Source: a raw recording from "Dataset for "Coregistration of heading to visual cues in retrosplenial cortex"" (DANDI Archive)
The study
Awake mice are head-fixed in a round, air-floated chamber with visual cues on its wall. Calcium activity is imaged in posterior dysgranular retrosplenial cortex, in local excitatory neurons or in axons from anterodorsal thalamus or higher visual areas, to study how the sense of heading relates to landmarks.

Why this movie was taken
It is one of many recordings, from the set of axons from higher visual areas AM/PM. A wild-type male received AAV-Syn-GCaMP6s there; brightening reports calcium rises from firing, and stray labelled cell bodies or dendrites may show. A motor turns wall and floor around the mouse; the wall pattern (stars and bars) repeats every 180°. Heading starts at 167°; full turns end at 18.9, 37.0 and 55.1 s. Cue positions are not recorded. Left: fluorescence; right: dF/F against each pixel's 25th percentile, -22.3% (black) to +141.6% (white). 1.82 µm per pixel. The clip is the first 600 of 7550 raw frames, averaged in fours (0.4 s per frame, 0-59.6 s, assuming 10 frames/s; the file states about 20). Sideways motion was corrected; sudden whole-field changes can be focus shifts. It was not selected for content and may be uneventful.

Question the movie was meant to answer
Does activity in these axons vary with heading relative to the chamber wall, and if so, where and when?

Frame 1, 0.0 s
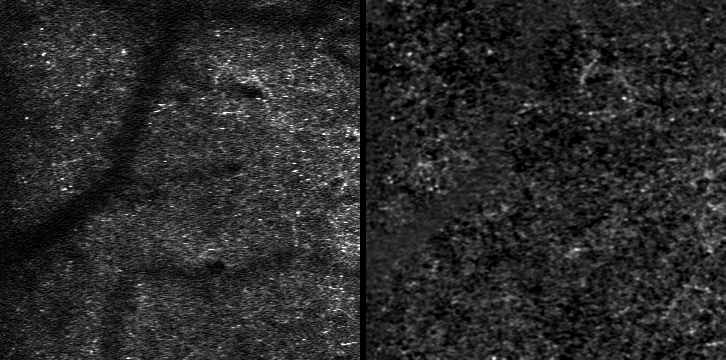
Axons from higher visual areas AM and PM run through the retrosplenial neuropil, where they could deliver visual landmark information to local circuits that help compute heading. Each axon carries spikes to strings of small swellings, the boutons. There, voltage-gated channels let calcium in to trigger transmitter release, and GCaMP6s brightens as it binds that calcium, rising over a few hundred milliseconds and decaying over a second or more. The raw image fits this: fine bright points and short streaks, probably boutons and axon segments, lie in a dim haze of unresolved fibres. Blood vessels cross it as dark branching bands because they contain no indicator and absorb light.

As the wall turns, a landmark-driven axon should fire when its preferred view arrives. Because the pattern repeats every 180°, purely visual drive should recur twice per turn, whereas a heading-specific signal should recur once.

At 167°, activity is sparse. Most of the neuropil sits near its low-fluorescence baseline, but a thin curved process beside a small vessel, a loose cluster of puncta on the far side of the large vessel and patches at the opposite margin are modestly raised. The curved process could be an axon or a stray dendrite. One frame cannot separate heading tuning from spontaneous firing or noise.

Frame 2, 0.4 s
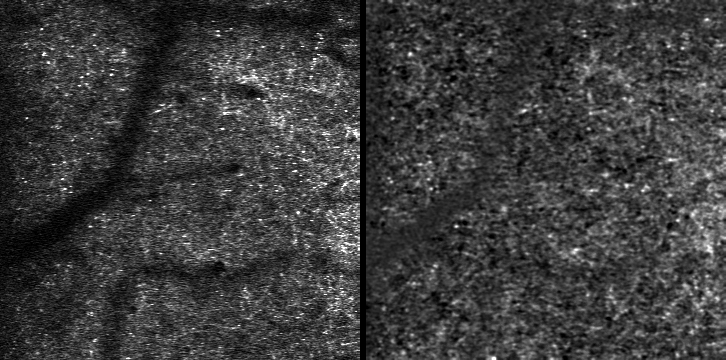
The neuropil brightens across the field within 0.4 s, by about 27% on average and most strongly toward the margin away from the large vessel, so many unresolved axons are probably firing together. Visual motion or arousal could drive such a shared rise, and GCaMP6s can respond this fast. The vessels keep nearly the same outlines, so a large depth shift is not needed to explain it. A change in illumination or detection as the clip begins could also lift the whole field, but would not by itself favour one side.

The curved process beside the small vessel loses about half its contrast in this step, faster than GCaMP6s normally decays, so its brightness at 0.0 s is weak evidence of firing; the brighter surroundings also hide it. The axon segment beside the large vessel rises to a clear streak by 0.4 s, while other scattered puncta need a lasting rise before they can be called active boutons. The wall has turned only about 8°, so this says nothing about heading tuning.

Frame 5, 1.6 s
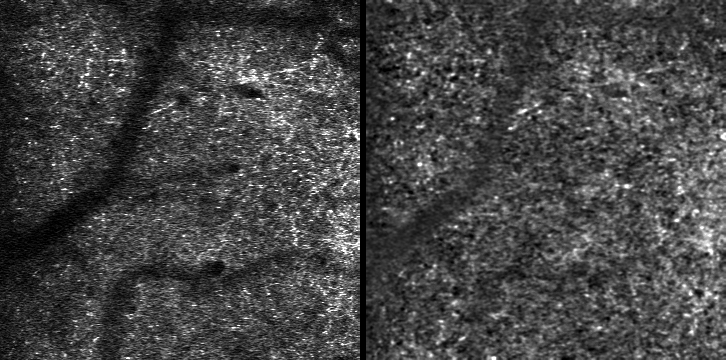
A short axon segment beside the large vessel has probably started firing. Its upper streak reached most of its final brightness by 0.4 s and holds through 1.6 s, when a second stretch nearer the vessel lights up abruptly. A rise held for more than a second fits GCaMP6s integrating several spikes better than noise does, and the later, separate onset of the second stretch suggests either another axon or boutons that admit calcium unequally. Across the field, a small pair of puncta behaves similarly, clearest at 0.8-1.2 s, so these are better candidates for active boutons than points that flicker between frames.

The neuropil keeps brightening, to about 39% above the first frame, most at the far margin, where one bouton is also strongly raised. The vessel branches show no consistent change in contrast, so shared axonal activity is a simpler reading than a large depth shift, although fine refocusing is not excluded.

The wall has moved about 30°, so any heading preference must wait for recurrence half a turn or a full turn later.

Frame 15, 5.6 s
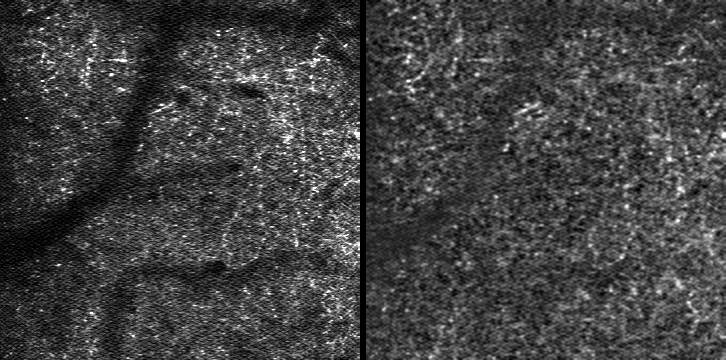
Shared activity holds at a plateau while individual axons follow their own course. Neuropil fluorescence falls only about 3% by 5.6 s, and the axon segment beside the large vessel stays bright, far longer than one brief GCaMP6s transient, so sustained or repeated bursts are likely. Fine detail softens across the whole field at 4.4 s, so its dip then is probably blur from movement rather than a pause in firing. Beads toward the vessel brighten from about 3.2 s, extending the active stretch. The far pair also stays raised, so its response was not brief.

A long beaded fibre in the far neuropil brightens gently from about 2.5 s and peaks near 5.2 s, at a heading of 268°, about 17-19% above its baseline. A group of puncta across the large vessel peaks earlier, near 2.8 s at 222°. Different fibres peaking at different headings is what landmark drive would produce, although one pass cannot prove it. If the repeating pattern drives them, the puncta should return near 12 s and the fibre near 14.5 s.

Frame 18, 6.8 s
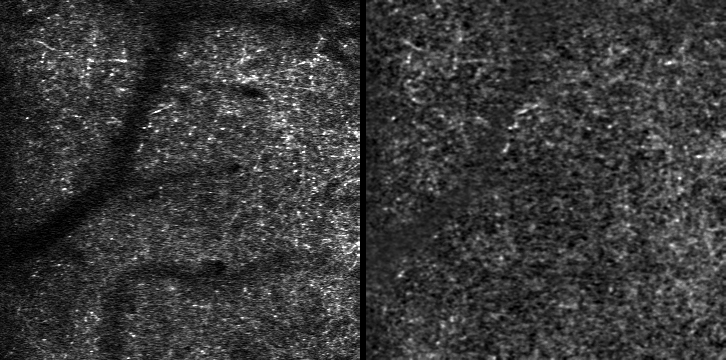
The shared activity begins to subside: neuropil fluorescence falls about 10% between 5.6 and 6.8 s, the first clear end to the plateau. Beside the large vessel, firing shifts along the active stretch rather than stopping. The upper streak stays raised, its near-parallel neighbour weakens, and the stretch and beads nearer the vessel strengthen. Small frame-to-frame dips in the upper streak are too quick for GCaMP6s to decay and reload, so noise or slight movement explains them better than paused firing.

The beaded fibre in the far neuropil is still near its peak. It rose over several seconds and stays up here, so it is not a one-frame refocusing event, although it looks most like separate puncta at 6.0 s. Across the large vessel, the thin branched processes are clearest at 6.0-6.4 s and partly fade by 6.8 s, probably another active axon.

The upper streak has now stayed bright over roughly 130° of rotation. That is broad for tuning to one landmark, and fits sustained arousal equally well.

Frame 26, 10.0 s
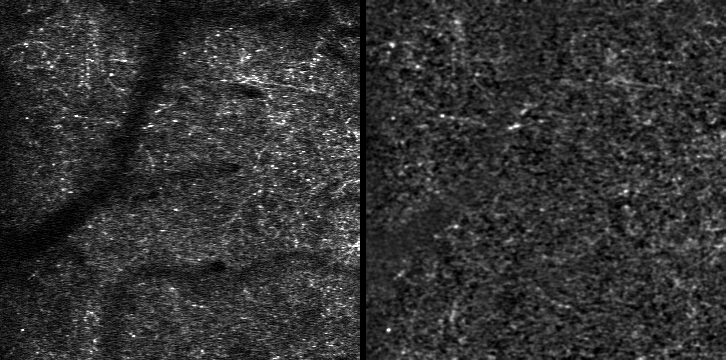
Active axons now diverge: those beside the large vessel stay raised while the beaded fibre in the far neuropil dims after about 7 s, as the view that may have driven it passes. A fibre that rises and falls smoothly over a limited range of headings is more consistent with visual drive than with sustained arousal.

Beside the vessel, the trailing beads lose about half their contrast by 8.0 s, while the lower stretch keeps strengthening and outlasts the upper streak at 10.0 s. The two therefore do not share one time course, suggesting separate axons or unequal calcium entry. The two neighbouring far puncta that stand out at 7.2 s were already raised several seconds earlier; both are weakening by 9.2 s, so this is a decline rather than a new response. Across the large vessel, the branched processes fade and a few puncta stand out from 8.4 s.

A long fibre near the small vessel shows on and off between 8.0 and 10.0 s, too faint to separate firing from slight movement. The streaks never went through a clear off phase, so a half-turn return near 10 s cannot be tested in them.

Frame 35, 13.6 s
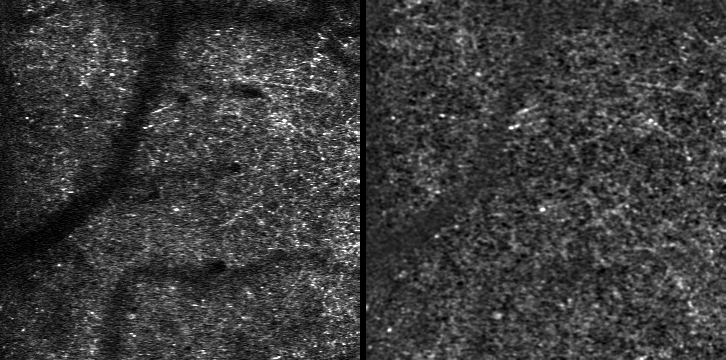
Puncta across the large vessel peak near 12.0 s, at a heading of 42°, half a turn after their first peak at 222°. Such a return is the first hint that the repeating wall pattern drives these axons. The beaded far fibre, by contrast, is at its dimmest near 11.6 s, so these fibres are not simply brightening together.

A bouton between the middle and lower vessel branches also becomes active. It is rising at 10.4 s, bright by 11.2 s and still bright at 13.6 s, while nearby neuropil flickers. Repeated spikes keeping calcium high explain this better than one burst. It came on about 215° into the turn, so pattern drive should renew it near 20.6 s and heading-specific drive near 29.6 s.

Beside the large vessel, the upper streak recovers and the two nearly match again by 13.6 s, so the upper streak's weakening at 10.0 s was not a lasting loss of activity. One far bouton rises again at 11.6 s and fades while its neighbour stays up. From 11.6 s the diffuse neuropil brightens by about 12%, probably the start of another shared rise.

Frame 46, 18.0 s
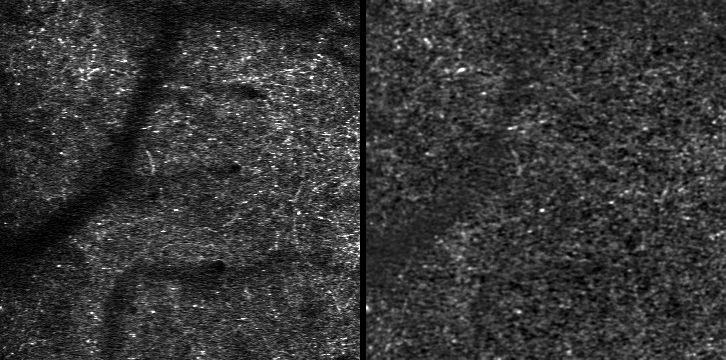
The beaded fibre in the far neuropil returns, peaking near 15 s at about 90°, half a turn after its peak at 268°. It was dark in between, so this recurrence fits drive by the repeating wall pattern, and it follows the puncta across the large vessel in the same order as before. Meanwhile the diffuse neuropil rises to a broad peak at 16.4 s, about 21% above its 11.6 s level, and falls by 18.0 s; because it spreads over the whole field, arousal or movement is a likelier cause than one landmark.

Beside the large vessel, the upper streak drops by about half at 15.2 s, while the lower stretch persists as a fading bead at 18.0 s. Fine detail softens at 14.8-16.0 s, so blur sharpens the apparent loss. Across that vessel, a short axon segment or bouton cluster lights up by 14.8 s and stays near the top of the range, as expected from sustained firing.

The bouton between the middle and lower branches stays bright, roughly 130° since onset, too broad for narrow landmark tuning. The curved process seen at 0.0 s does not return at its own position.

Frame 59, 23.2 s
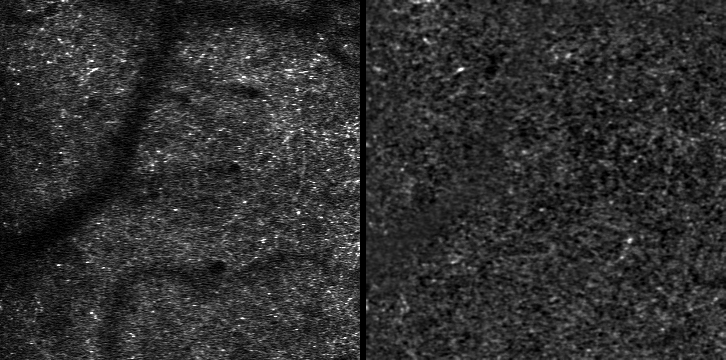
Axons with different heading preferences take turns again. The puncta across the large vessel peak for a third time, near 21.6 s at 224°, within a few degrees of their first peak, while the beaded far fibre is darkest at 20 s and brightens by 23.2 s, approaching the headings near 270° where it first peaked. This order matches the first turn and supports visual drive.

The axon segments beside the large vessel behave differently. They showed at the same headings in the first turn, yet now only faint remnants remain, which argues against simple heading locking there. The segment across the vessel stays bright throughout, too broad for narrow tuning.

The bouton between the middle and lower branches declines slowly, to about half its 18 s contrast by 23.2 s without disappearing, too slowly for calcium clearing after one burst. It is not renewed near 20.6 s. Another bouton farther along is strongest at 20.8 s, and one above the small vessel rises at 20.8-21.2 s.

In the far neuropil, an axon segment with a beaded tail starts firing at 22.0 s. Pattern drive predicts its return near 31.5 s, heading-specific drive near 40.5 s.

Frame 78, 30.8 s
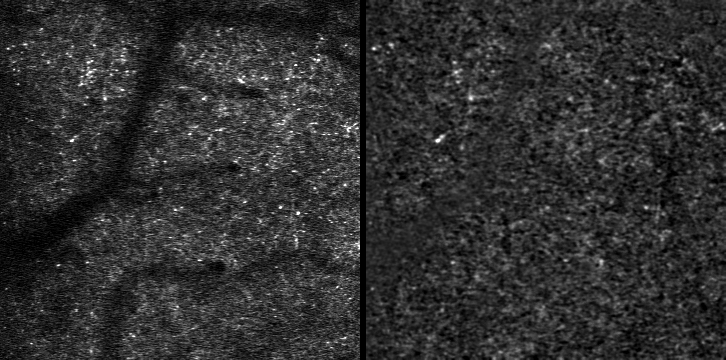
The rhythm of half-turn responses continues. The beaded far fibre peaks for a third time near 24-25 s, at 270-290°, is dark by 28.8 s, and gives way to the puncta across the large vessel, which peak near 30.4 s at about 37°. Those puncta rose at 42° in the first turn as well, so the same fibres respond at similar headings.

Other boutons fire on their own schedules. Paired puncta beside the lower vessel branch appear at 24.0 s, hold through 28 s and fade by 30.8 s; a decline this slow means firing waned gradually, since GCaMP6s clears a brief burst faster. The far segment with the beaded tail fades by 24.8 s. The bouton between the middle and lower branches weakens but is still faintly raised at 30.8 s, without the renewal expected near 29.6 s, against stable heading tuning.

Across the large vessel, the long-active segment drops to about 60% of its contrast at 25.6 s and lingers until about 30 s. Two different puncta stand out by 28.4 s: one peaks near 29.6 s while the other strengthens into a short streak at 30.8 s, suggesting separate activity.

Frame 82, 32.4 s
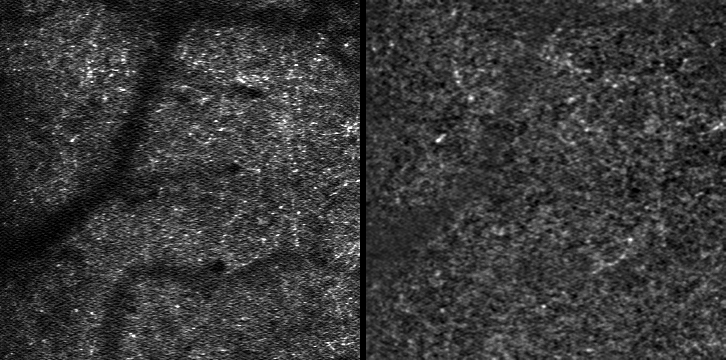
A thin, curved axon segment beyond the end of the lower vessel branch fires again. A bouton and the beads trailing from it rise together at 31.6 s, as expected when spikes quickly invade all the boutons of one axon, and more of the fibre shows by 32.4 s. Its bouton and tail lie in the same place as the beaded segment that was active at 22.0-24.4 s, so this is probably one axon. Its first response was near 245° and this one is at 60-77°, half a turn apart, which is the return predicted for drive by the repeating wall pattern.

The beaded fibre in the far neuropil also brightens as these headings approach. Across the large vessel, the short streak changes length from frame to frame, but its brightest bouton stays steady, so its calcium remains high. Below the vessel branch, a separate punctum holds from 31.2 s.

The diffuse neuropil rises by about 11%, so part of the brightening is shared across axons. Pattern drive would bring the curved segment back near 40.7 s; heading-specific drive, near 49.7 s.

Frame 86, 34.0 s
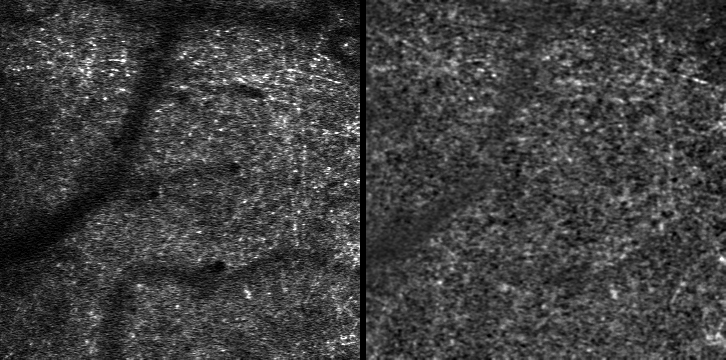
The long beaded fibre in the far neuropil reaches another peak at 32.8-33.2 s, near 90°, and stands out as a row of puncta beside a parallel row. It peaked near 90° one turn earlier and near 270° half a turn earlier, so its appearance is better explained by landmark-driven firing than by fibres happening to drift into focus. It looks weaker at 33.6 s, but fine detail softens across the field then.

The diffuse neuropil climbs to a peak at 34.0 s, about 26% above its 29.6 s level. Its last peak, at 16.4 s, came at a similar heading, near 115°, but spread over the whole field both times, so arousal or movement remains possible.

Across the large vessel, the short streak loses most of its contrast between 32.4 and 33.6 s, rapid for GCaMP6s, and the curved segment fades by 34.0 s; blur probably speeds both losses. Puncta near the top of the large vessel are drawn out sideways at 34.0 s, suggesting fast brain motion. A short process at the far margin stands out then, but needs to persist before I call it active.

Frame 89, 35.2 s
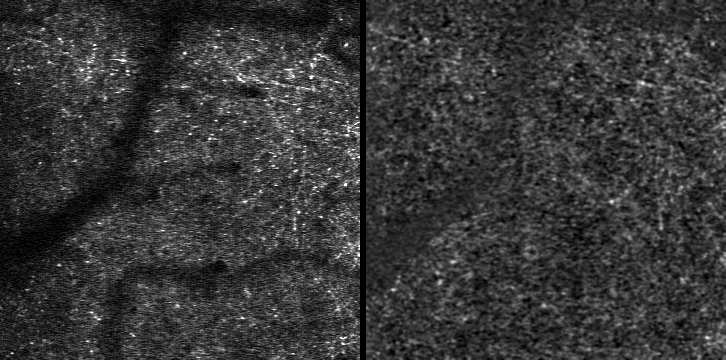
A long, thin axon beside the small vessel probably carries a modest calcium rise. Much of its length stands out at 34.4 s; by 35.2 s the far stretch has faded while one bouton and a short stretch beside it stay raised. The short process at the far margin, nearly in line with it, persists through 34.8 s and fades by 35.2 s, so it passes the persistence test I set. The two could be parts of one fibre, but I cannot trace a connection.

The rows of puncta in the far neuropil show again at 34.4 s, after the blur passes, and then weaken as the heading moves beyond about 115°. That gradual loss continues the decline from their peak near 90°, so the brief gap at 33.6 s was probably reduced sharpness rather than a pause in firing. The pair below the lower vessel weakens at once and is lost, so I would not call it active.

The wider neuropil settles by about 9% from its 34.0 s peak. If the long fibre's rise is pattern-driven, it should recur near 43.5 s; if heading-specific, near 52.5 s.

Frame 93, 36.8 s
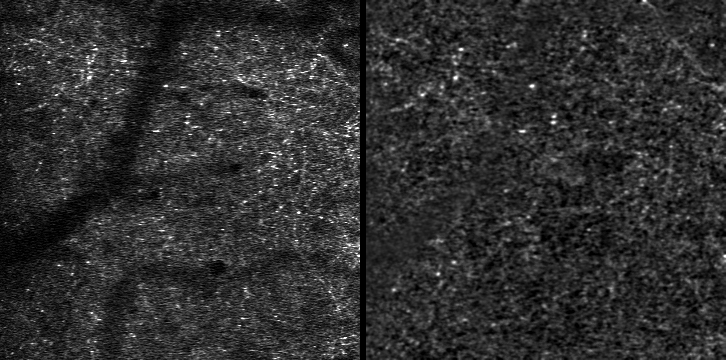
Boutons on both sides of the large vessel probably fire together, perhaps as branches of one axon or as several axons sharing an input. Compact puncta, including a close pair, stand out abruptly at 36.4 s and stay bright at 36.8 s, near the top of the dF/F range. GCaMP6s can rise this fast during a burst. The vessels keep their outlines and the surrounding neuropil dims, so firing explains these isolated spots better than a large depth shift, though fine refocusing is not excluded.

The shared neuropil activity continues to wane, falling about 10% from 35.2 to 36.8 s. The beaded far fibre dims as the heading passes 150°, as it did at equivalent headings on each earlier half turn. The long fibre beside the small vessel stays visible at 35.6 s but is lost at 36.0 s, too quickly for calcium clearing alone.

A thin process emerges from 36.0 s beside the vessel near the far margin. It lies away from the curved process seen at 0.0 s, so it is not that fibre returning after two turns. The new boutons should return near 45.5 s if pattern-driven, or near 54.5 s if heading-specific.

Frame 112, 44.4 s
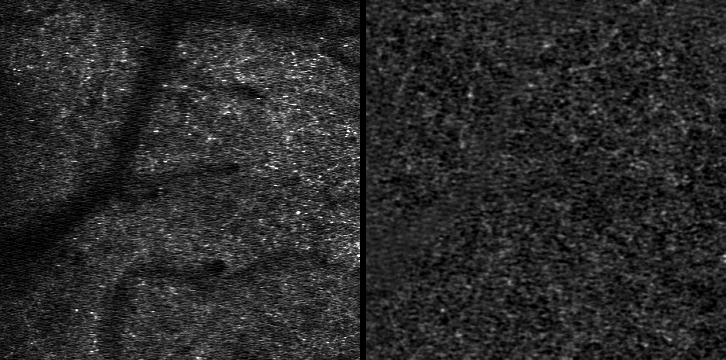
Shared neuropil activity sinks to its lowest level near 40 s, while heading-related responses continue against that quieter background. The puncta across the large vessel peak near 38.8 s, at about 205°, and the beaded far fibre peaks at 42.0 s, at 269°, both close to their headings a full turn earlier. Their persistence while the neuropil is dim argues that general brightening does not create them.

The boutons that lit up together at 36.4 s lose calcium at different rates: those across the large vessel have largely faded by 38.0 s, while the close pair is about halved by 39.2 s and gone by about 42 s. That mismatch weakens the idea that all belong to one axon.

The thin process near the far margin stands out as a straight, continuous fibre at 38.8-41.6 s, and a bouton at that margin stays bright from 38.0 to about 41 s, both consistent with sustained firing.

The curved segment's bouton is absent at 40.8 s but shows a weaker, late rise at 42.0-42.8 s, partial support for pattern drive. The long fibre shows no clear return at 43.2 s. Across the large vessel, a short segment brightens by 43.2 s and persists to 44.4 s.

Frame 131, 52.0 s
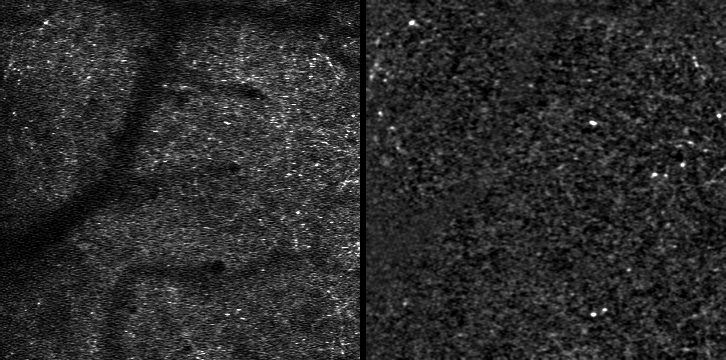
Several scattered boutons start firing together at 50.0-50.4 s: one between the small vessel and the middle branch, a pair below the lower vessel and one in the far neuropil. All jump from baseline to near the top of the range within about 0.8 s and mostly hold at 52.0 s, when more boutons join. A punctum across the large vessel was already up by 49.6 s, and one far bouton begins at 51.6 s, so recruitment is staggered, favouring several axons sharing a drive such as arousal. The neuropil barely changes and vessel outlines hold, so neither general brightening nor a large depth shift explains it. None of these boutons was bright one turn earlier, so the burst itself is not locked to heading.

The beaded far fibre, by contrast, peaks again near 51 s at about 90°, its sixth peak at half-turn spacing. It keeps this rhythm whether or not the bright boutons fire.

Earlier, thin fibres in the far neuropil emerge at 45.6 s and spread into a diffuse patch by 48.0 s. The 36.4 s burst has no clear repeat at 45.6 s, and the curved segment is absent at 49.6-51 s, so its half-turn response is not invariable.

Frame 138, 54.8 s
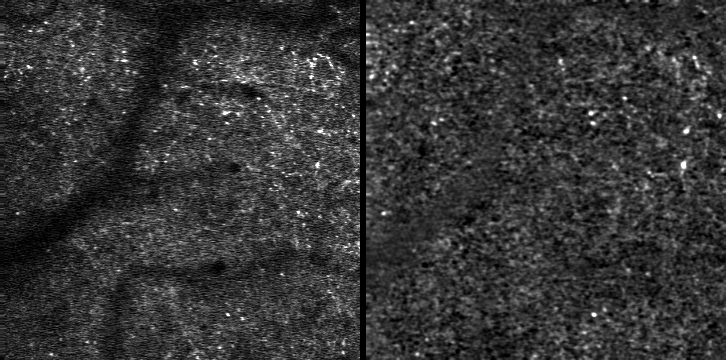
Two far-neuropil boutons keep firing while the wider group falls out of step. One, up since 51.6 s, saturates the range by 52.4 s and a short tail of axon brightens beside it from about 53 s; the other rises sharply at 52.4-52.8 s. Both stay bright to 54.8 s, as expected if repeated spikes keep calcium high. Another far bouton is less than half its peak by 53.2 s, and below the lower vessel one of two boutons dims but is not lost. These unequal durations weaken the single shared drive I suggested.

Between the small vessel and the middle branch, the original bouton dims slowly while a close neighbour rises from 52.8 s and roughly matches it by 54.0 s, suggesting separate calcium entry. None of these sites is where the 36.4 s boutons were, so they are not that burst returning at 54.5 s.

A different far bouton rises and falls around 54.0 s, at 147°. It also peaked near 17.6, 26.8, 35.6 and 44.8 s, close to 145° or 325° each time, another axon that follows the repeating wall pattern but prefers different headings from the beaded fibre.

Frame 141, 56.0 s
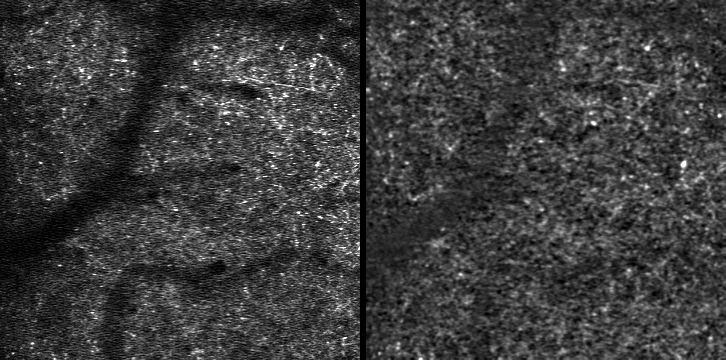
The boutons recruited earlier are falling quiet at different rates, while one far-neuropil bouton keeps a high calcium level. That bouton stays bright to 56.0 s, but its neighbour drops to about 60% of its contrast. The brighter bouton below the lower vessel weakens sharply at 56.0 s, and between the small vessel and the middle branch one of the pair fades while the other holds. Such staggered declines fit GCaMP6s clearing after separate spike trains better than one focus change. Across the large vessel, the punctum that was strongest at 54.4 s is gone by 55.6 s, and the far bouton that prefers headings near 145° and 325° also fades as the mouse turns past 180°.

At the same time the whole neuropil begins another shared rise, about 8% by 56.0 s, spreading across the field as earlier waves did. Vessel detail varies slightly around 55.2 s, so some movement contributes.

A long, thin fibre emerges beside the small vessel at 56.0 s. It is not the process seen at 0.0 s or near 36 s, which lie elsewhere, so it gives no support for a response tied to turn ends.

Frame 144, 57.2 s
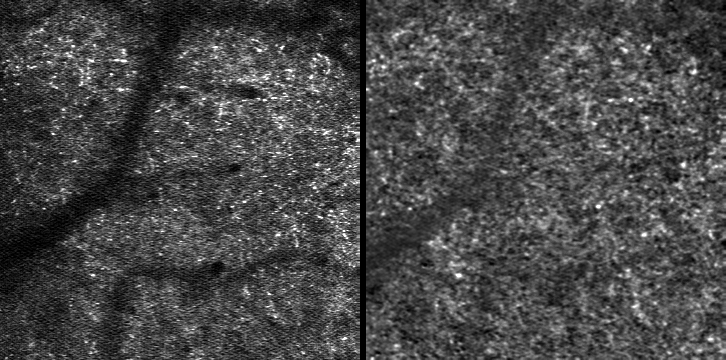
Shared neuropil activity surges to its highest level of the clip at 57.2 s, about 12% above 56.0 s and across the whole field. Many axons firing together, perhaps with arousal or a movement, would produce this. Earlier surges at about 1.6, 16.4 and 34.0 s came at headings from roughly 110° to 200°, and none came near 52 s, so these surges do not simply follow the wall. The vessels change little, though slight softening at 56.4 s shows some movement.

The far-neuropil bouton dips by only about a tenth at 56.4 s and recovers by 56.8 s; GCaMP6s does not clear and refill that fast, so its calcium probably stays high. The long fibre beside the small vessel breaks up at 56.4 s and is lost by 56.8 s. New puncta below the small vessel at 57.2 s need to persist before I call them active.

A bouton beside the bend of the lower vessel rises at 56.0-56.4 s and stays raised, a better candidate for firing. A faint beaded segment below that vessel's far extension emerges at 56.8 s. The bouton between the small vessel and the middle branch fades, consistent with calcium clearing.

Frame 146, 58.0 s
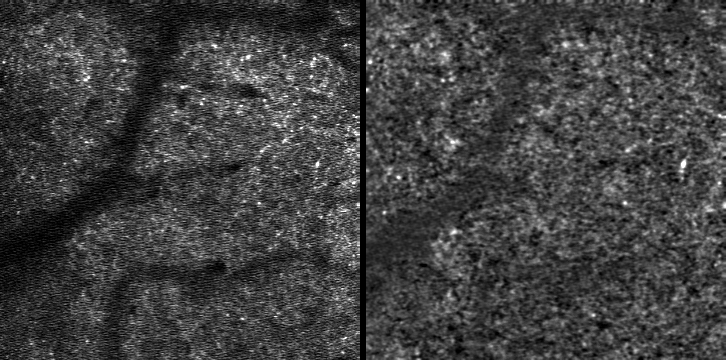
An axon in the far neuropil fires on while the shared surge subsides. Its bouton recovers from a small dip at 57.2 s and is bright again by 57.6-58.0 s, when small beads trail from it. A rise along one short stretch fits spikes loading several boutons with calcium, and it strengthens while the surrounding neuropil falls by about 7%, so general brightening cannot explain it. It is the bouton raised since about 52 s; its activity therefore spans roughly 120° of rotation, too broad for narrow landmark tuning.

Across the large vessel, a small cluster brightens by 57.6 s and is stronger at 58.0 s, perhaps a second active axon. The puncta below the small vessel are gone by 58.0 s, so their brightening was brief. The bouton by the lower vessel's bend weakens at 58.0 s but remains above its surroundings; fine detail softens across the field at 57.6-58.0 s, which probably exaggerates the dip. The beaded segment below that vessel's far extension is lost, so I trust its firing less.

